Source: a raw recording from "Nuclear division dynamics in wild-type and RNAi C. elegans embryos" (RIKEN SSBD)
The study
A collection of 3D time-lapse recordings of early C. elegans embryos, either wild type or with one gene silenced by RNAi, made to measure nuclear division dynamics.

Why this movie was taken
It is one recording of many, of an embryo after RNAi of nmt-1 (T17E9.2). Wild-type (N2) recordings in the same collection allow comparison. It was not chosen for what it shows and may be uneventful. Imaging is label-free DIC: there is no fluorescent marker, and contrast comes from differences in refractive index. The six panels are six focal planes of the same embryo, 3.5 µm apart, in reading order (three above, three below), so a nucleus can pass from one panel to the next; they are not six embryos. Material between or outside these planes may be missed. Scale 0.158 µm per pixel. There are 180 frames, 40 s apart, from 0 to 119.3 min; time zero is the start of recording, and time since fertilisation is not recorded. Anterior is not marked. Each frame was shrunk and divided by its median brightness, so overall brightness changes over time cannot be interpreted. 34 frames are missing and appear black; this is not a biological event. How strongly the gene was silenced is not stated.

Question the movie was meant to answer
When and where do nuclei appear, move and divide in this RNAi-treated embryo, and do the timing and arrangement of divisions differ from wild type?

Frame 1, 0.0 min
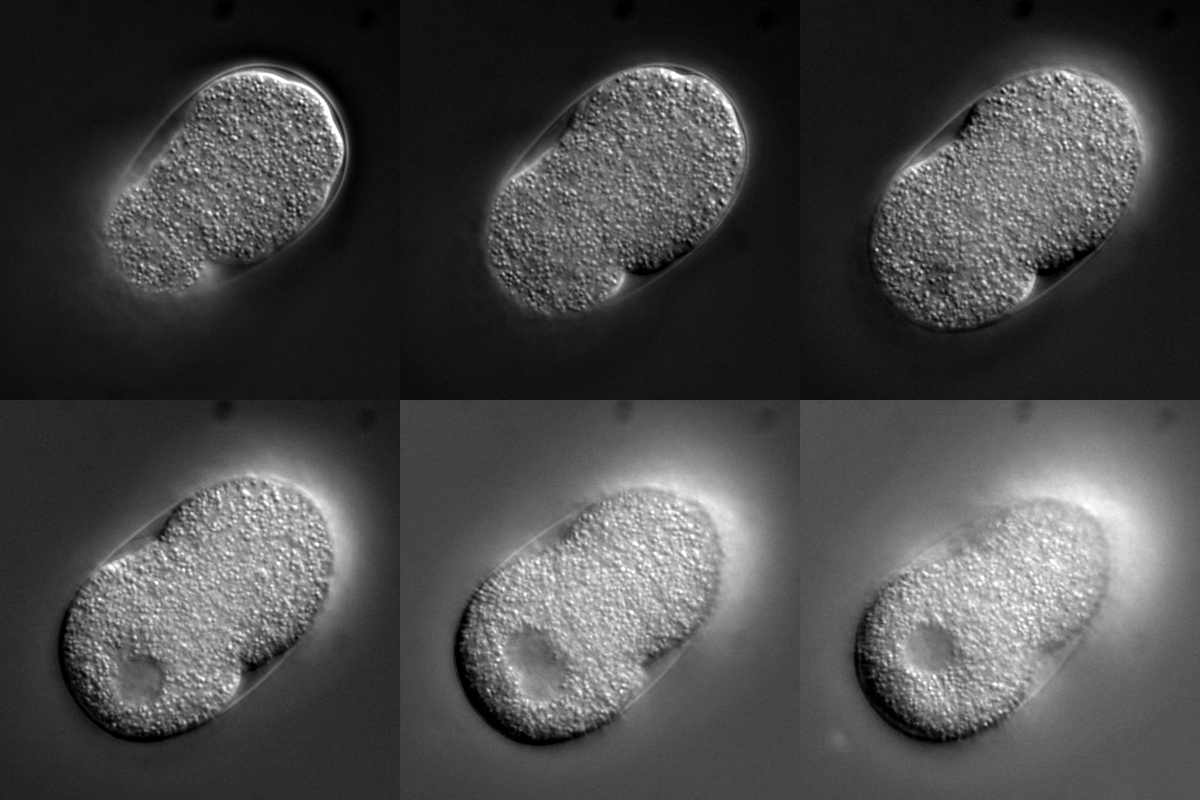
This is a one-cell *C. elegans* embryo inside its eggshell. Yolk and other granules scatter in DIC, while nuclei exclude them and appear as smooth clearings. In wild type, sperm-derived centrosomes trigger actomyosin flow toward the future anterior and set up PAR polarity. Contractility makes a temporary pseudocleavage furrow, the maternal pronucleus migrates to meet the paternal one at the posterior, and an off-centre spindle then divides the zygote into a larger AB and a smaller P1. Here nmt-1 is silenced. Its product, N-myristoyltransferase, adds a lipid anchor to proteins such as Arf GTPases and some Gα subunits, so its loss could disturb membrane traffic, cortex or spindle positioning. The recording tests whether nuclear timing and placement change.

The zygote is probably in pseudocleavage: the cortex is drawn in on both sides across several planes, yet cytoplasm remains continuous through the waist, with no spindle visible. Cytokinesis is less likely, since the only clearing lies in one half, in the three deeper planes. It is elongated and shifts between planes, so it may be one pronucleus or two abutting. If two, that end is probably posterior; if only the maternal one, anterior. Nothing yet shows a defect.

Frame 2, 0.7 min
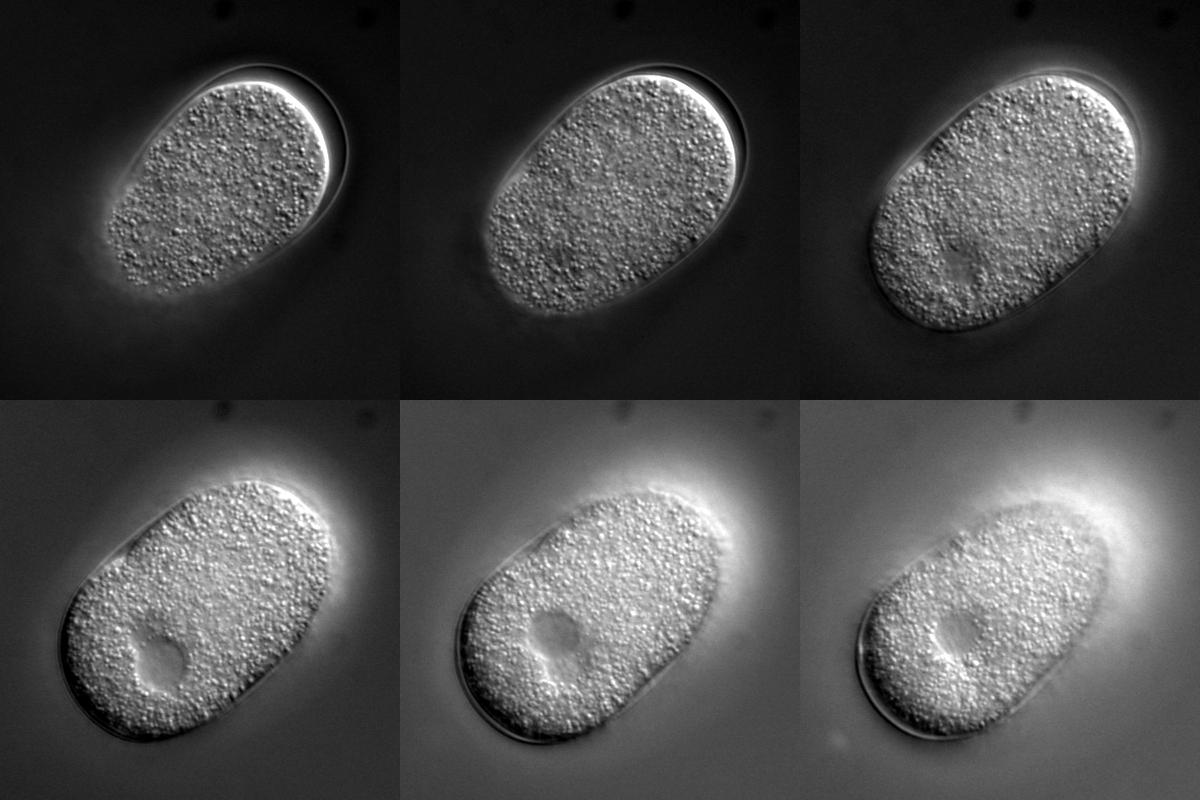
The zygote has relaxed its pseudocleavage furrow: both indentations are almost gone, and cytoplasm fills the former waist without a membrane between halves. This settles the earlier doubt in favour of pseudocleavage, since a cytokinetic furrow would normally complete. As the sides bulge back out, the cell draws away from the eggshell at its ends, so volume is being redistributed within the shell. Cortical actomyosin tension around the waist has probably fallen, as it does in wild type around pronuclear meeting.

The nuclear clearing has moved a few micrometres toward the cell centre and now reaches a shallower plane. It looks more like two abutting clearings, side by side across the long axis and partly at different depths, which favours paired pronuclei and makes this end probably posterior. Microtubules and dynein from the sperm centrosomes probably drive this centration, though neither is visible. Furrow loss within 40 s seems brisk, but one interval cannot establish a defect.

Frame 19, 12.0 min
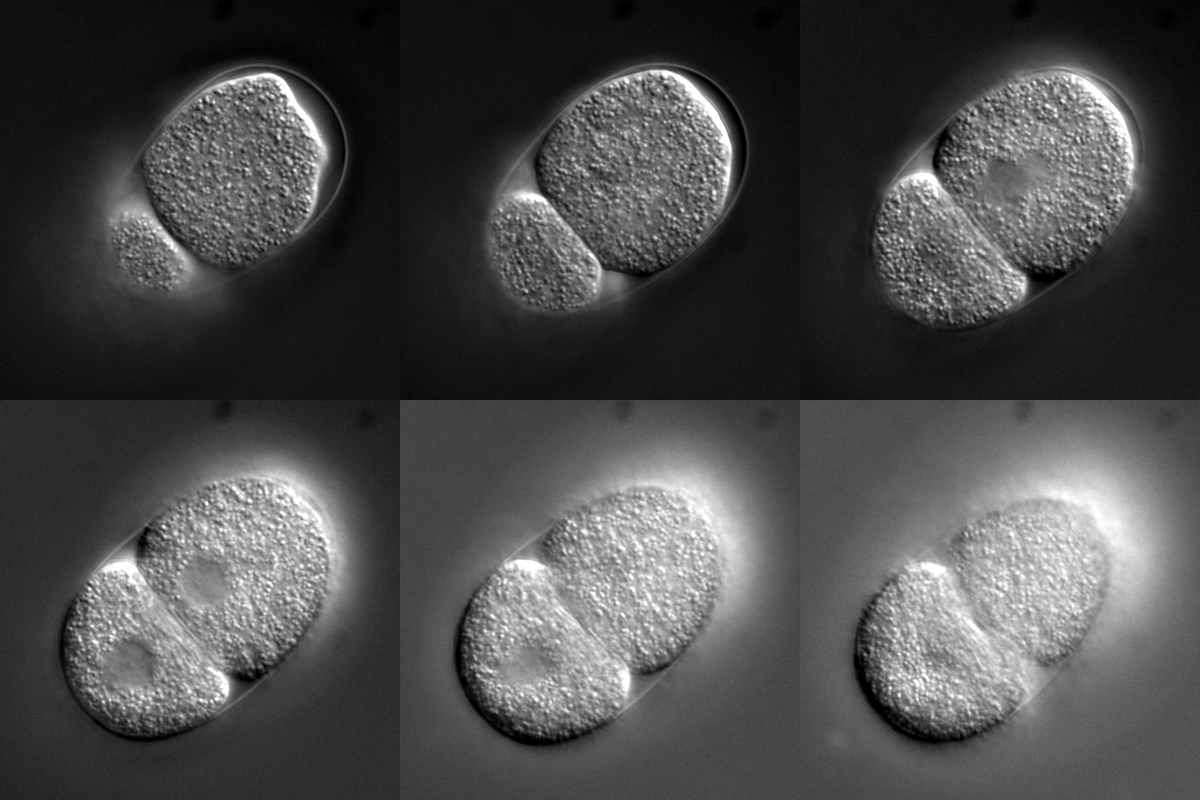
The zygote has completed its first mitosis and divided unequally. The pronuclear clearing reached mid-cell by 2.7 min, then faded by 4.7 min as the nuclear envelopes broke down and granules closed in around the forming spindle. Between 6.7 and 8.0 min a furrow cut in from both sides, and by 10.0 min a boundary separated two cells, each with a reforming nucleus. This membrane persists, unlike pseudocleavage.

The larger cell is probably AB and the smaller P1, making the pronuclear meeting end posterior, as suspected. At 12.0 min both nuclei are round interphase clearings, and AB's has moved slightly away from the new boundary.

In wild type, Gα with GPR-1/2 and LIN-5 anchors dynein that pulls the spindle posteriorly. Unequal cleavage therefore suggests enough of this pathway survived silencing, although the embryo's tilt in depth makes the size ratio rough. The pace looks close to wild type. AB's angular anterior surface may reflect cortical contraction, but is not clearly a defect.

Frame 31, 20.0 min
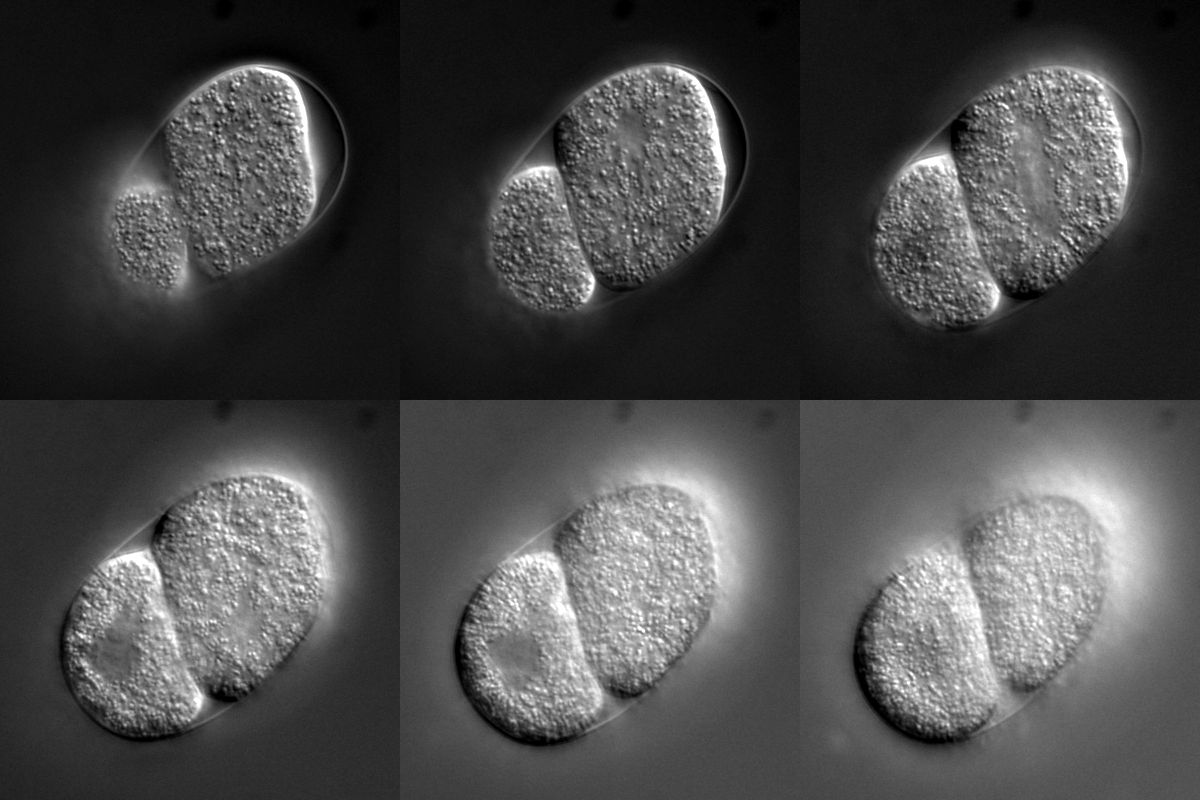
AB has entered mitosis ahead of P1 and is now probably in anaphase. Its nucleus moved off the P1 boundary to the cell centre by 14.7 min and stayed a distinct clearing until 17.3 min. By 18.7 min it had lost its sharp outline as the envelope broke down.

At 20.0 min AB has lengthened obliquely across the embryo, with an elongated granule-poor zone along that axis. Paler patches toward its ends, at different depths, are probably the centrosome regions of a tilted spindle. Pushing within the confining shell probably explains the tilted AB-P1 boundary. No furrow is visible yet. In wild type AB's spindle starts transverse and skews in anaphase.

P1's nuclear clearing persists but is less crisp, perhaps nearing breakdown. In wild type PAR-dependent differences in cell-cycle regulators and DNA-replication checkpoint delay P1, so this asynchrony suggests polarity was at least partly preserved. AB's earlier angular surface smoothed by 14.7 min, so it was transient; the anterior has flattened again with mitotic elongation.

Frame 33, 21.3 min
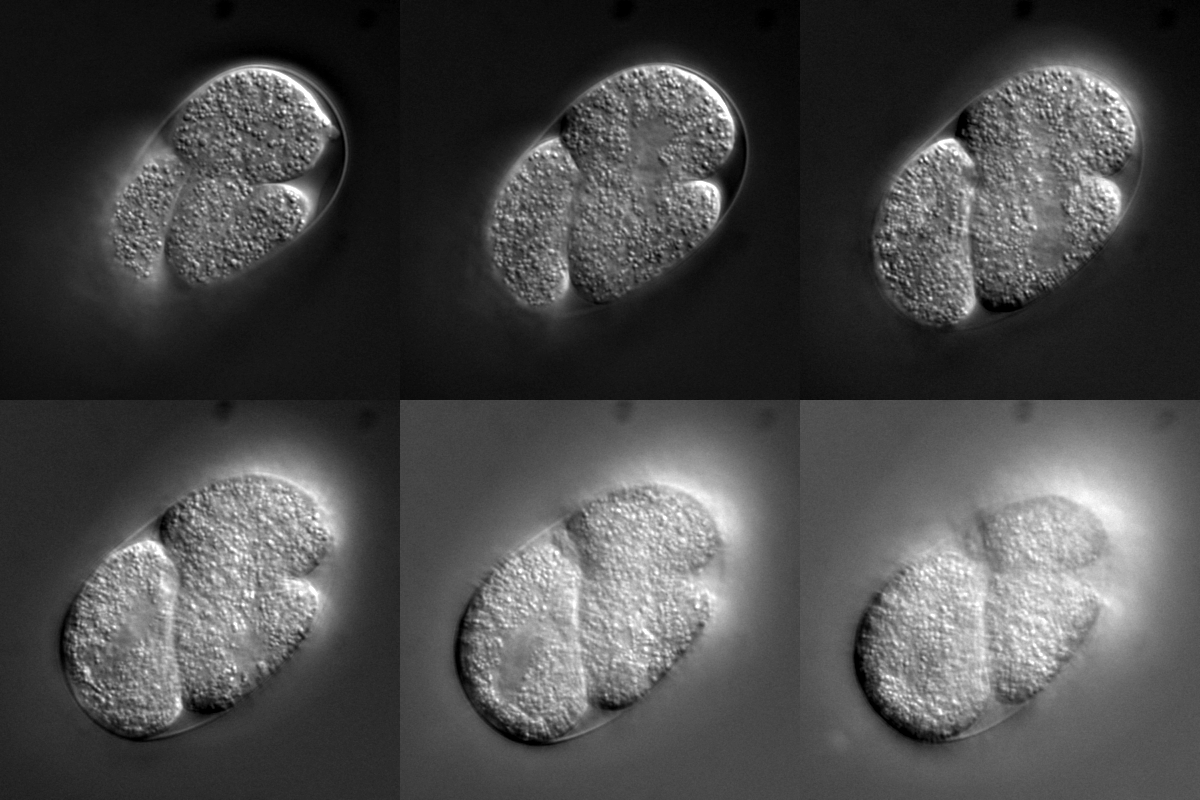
AB is now in cytokinesis, confirming that it was in anaphase at 20.0 min. Within 80 s, a deep furrow has cut in from its free anterior surface. The shallowest and deepest planes already show a boundary across AB, but granular cytoplasm remains continuous in the middle planes, where the side touching P1 is barely indented. The furrow is therefore closing unevenly. The actomyosin ring is probably constricting under spindle signals, with P1 contact perhaps resisting ingression; wild-type rings also close off-centre.

Granule-poor regions in the two halves lie at different depths, supporting a tilted spindle. The half with less P1 contact sits farther anterior and is probably ABa, the other ABp. As they round into the shell's anterior gap, P1 extends along its side and their shared boundary turns.

P1 has lost its round nuclear outline since 20.0 min, leaving an elongated smooth zone. Its envelope has probably broken down and its spindle is forming, but no furrow is visible. AB's lead is therefore maintained, with no clear defect yet.

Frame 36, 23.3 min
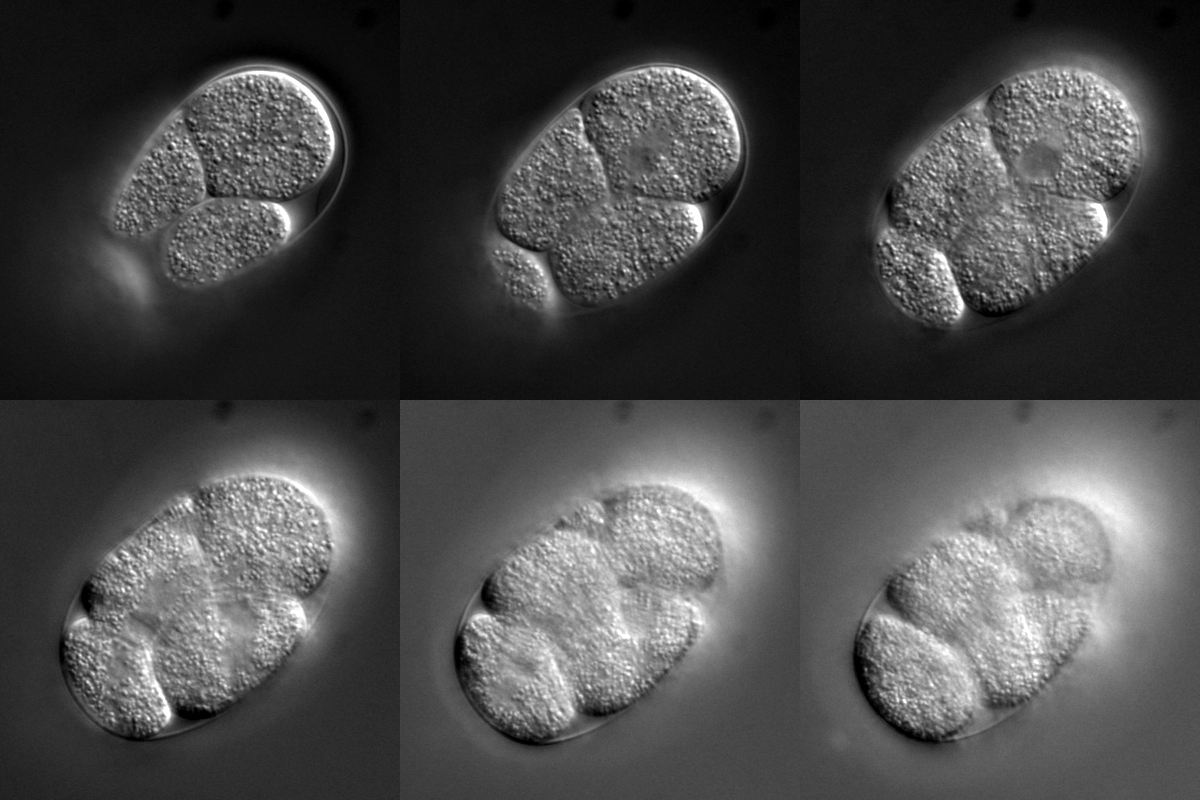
P1 has now divided about two minutes after AB, close to the wild-type lag. By 22.7 min P1 had lengthened along AB's flank, and at 23.3 min furrows from both sides separate a smaller posterior cell, probably P2, from a larger one, probably EMS. Their boundary is clear in shallow and deep planes, but closure in the middle is uncertain.

The anaphase spindle probably drove this elongation and pushed EMS past ABp toward ABa. With the shell confining them, the four cells fit into a diamond: ABa anterior, P2 posterior, ABp and EMS between them and touching. AB's furrow has closed in most planes, and ABa's nucleus has re-formed as a round clearing near the ABp boundary.

P1's unequal split suggests its polarity also survived silencing; timing and arrangement still look near normal.

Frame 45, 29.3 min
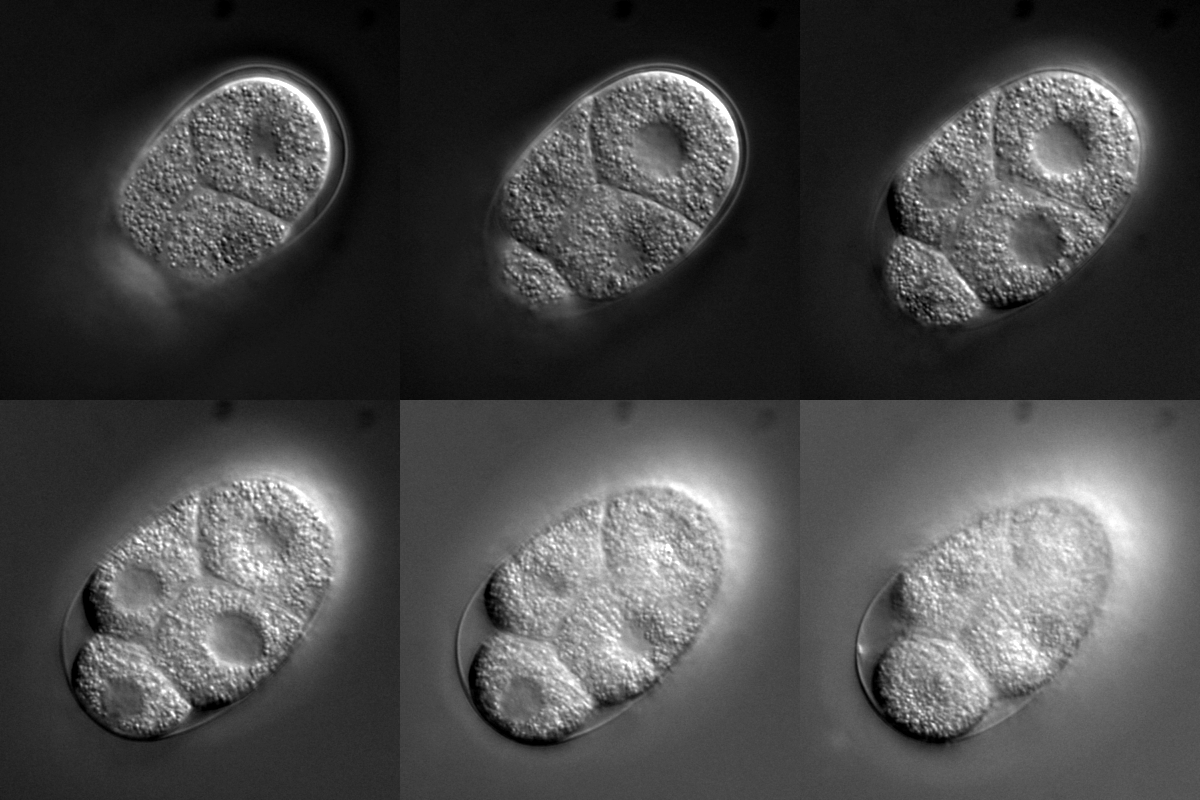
The embryo has settled into four-cell interphase, and all four nuclei have re-formed. ABa's clearing was already present and ABp's was distinct by 24.0 min. P2's was recognisable by 25.3 min and EMS's was clear by 27.3 min, so AB's daughters keep the head start inherited from their mother. Nuclear import and chromatin decondensation are probably swelling these nuclei. ABa's clearing grows visibly and shifts from the ABp boundary toward the cell centre, while EMS and P2 nuclei remain smaller, as expected of younger nuclei.

The cells have also relaxed. The deep notch between ABa and ABp has closed, and their contact is now long and straight, probably as mitotic cortical tension fell and adhesion spread. EMS and P2 now have a boundary through all the planes, resolving the earlier doubt about closure, though a fluid-filled gap opens beside them under the shell.

ABp and EMS both touch P2; in wild type this contact permits Notch and Wnt signalling respectively. The arrangement shows no clear defect.

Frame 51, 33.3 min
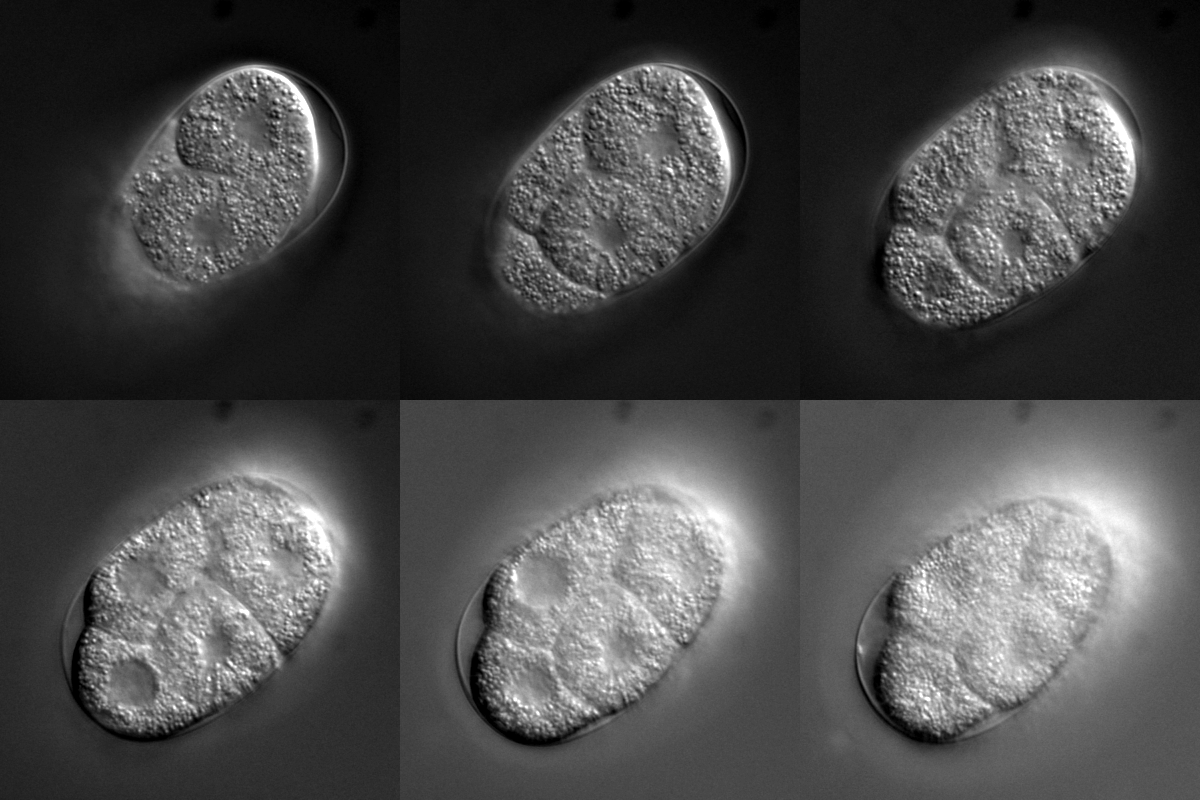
ABa and ABp have entered their next mitosis almost together, about 13 minutes after AB's anaphase, while EMS and P2 remain in interphase with intact nuclei. ABp's large nucleus began shrinking and losing its sharp outline by 30.7 min, and ABa's followed over the next 40–80 s, so their envelopes were breaking down. Each cell now has a smaller, ill-defined granule-poor zone that continues through several focal planes. In ABp, granules radiate from this zone in shallow and deeper planes, as around asters seen roughly end-on, so its spindle probably lies steeply in depth, along the left–right axis as in wild type. ABa's zone does not show this clearly, so its spindle direction cannot yet be read. Both may be in metaphase or early anaphase, with no clear furrow yet.

Both cells are also changing shape, probably through mitotic cortical tension and spindle elongation. Their straight contact now curves around ABp, and ABa pulls away from the shell in shallow planes. EMS's nucleus has moved deeper, probably as EMS is pushed aside. The AB-first order persists, without an obvious defect.

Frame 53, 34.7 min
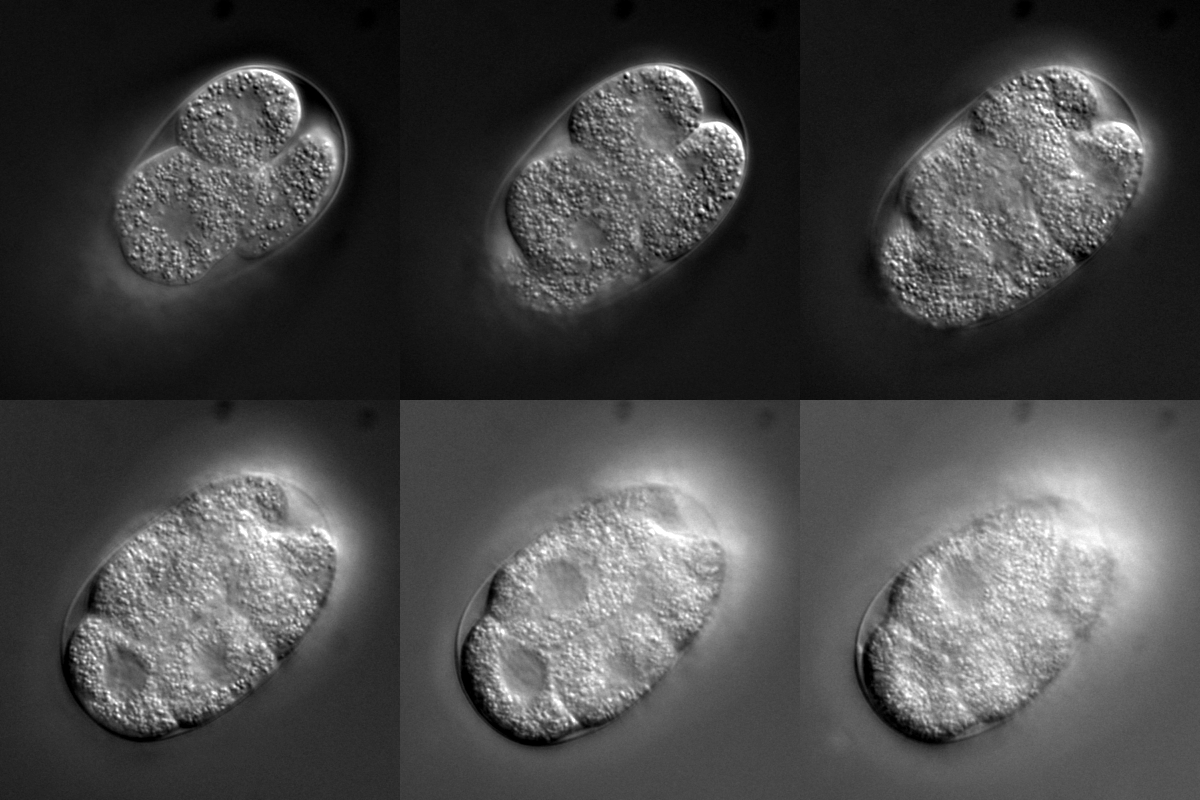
ABa has gone into cytokinesis, so it was in or near anaphase at 33.3 min. A notch in its free anterior surface appeared by 34.0 min and is now deep across the first four planes, leaving one lobe on the EMS side and another on the ABp side. The granule-poor zones of the two lobes lie at partly different depths, so ABa's spindle was probably oblique. The lobes round into the anterior shell gap, but full closure is uncertain.

ABp is probably dividing too: clearings persist shallow and deep while its once-crisp mid-plane outline has blurred. A furrow roughly parallel to the focal planes would do this, but it is unresolved. ABp's shallow part also spreads over P2.

EMS and P2 have not divided. EMS's nucleus is deeper still, and P2's has become elongated, perhaps squeezed by neighbours or pulled by its centrosomes before mitosis. The AB-first order holds.

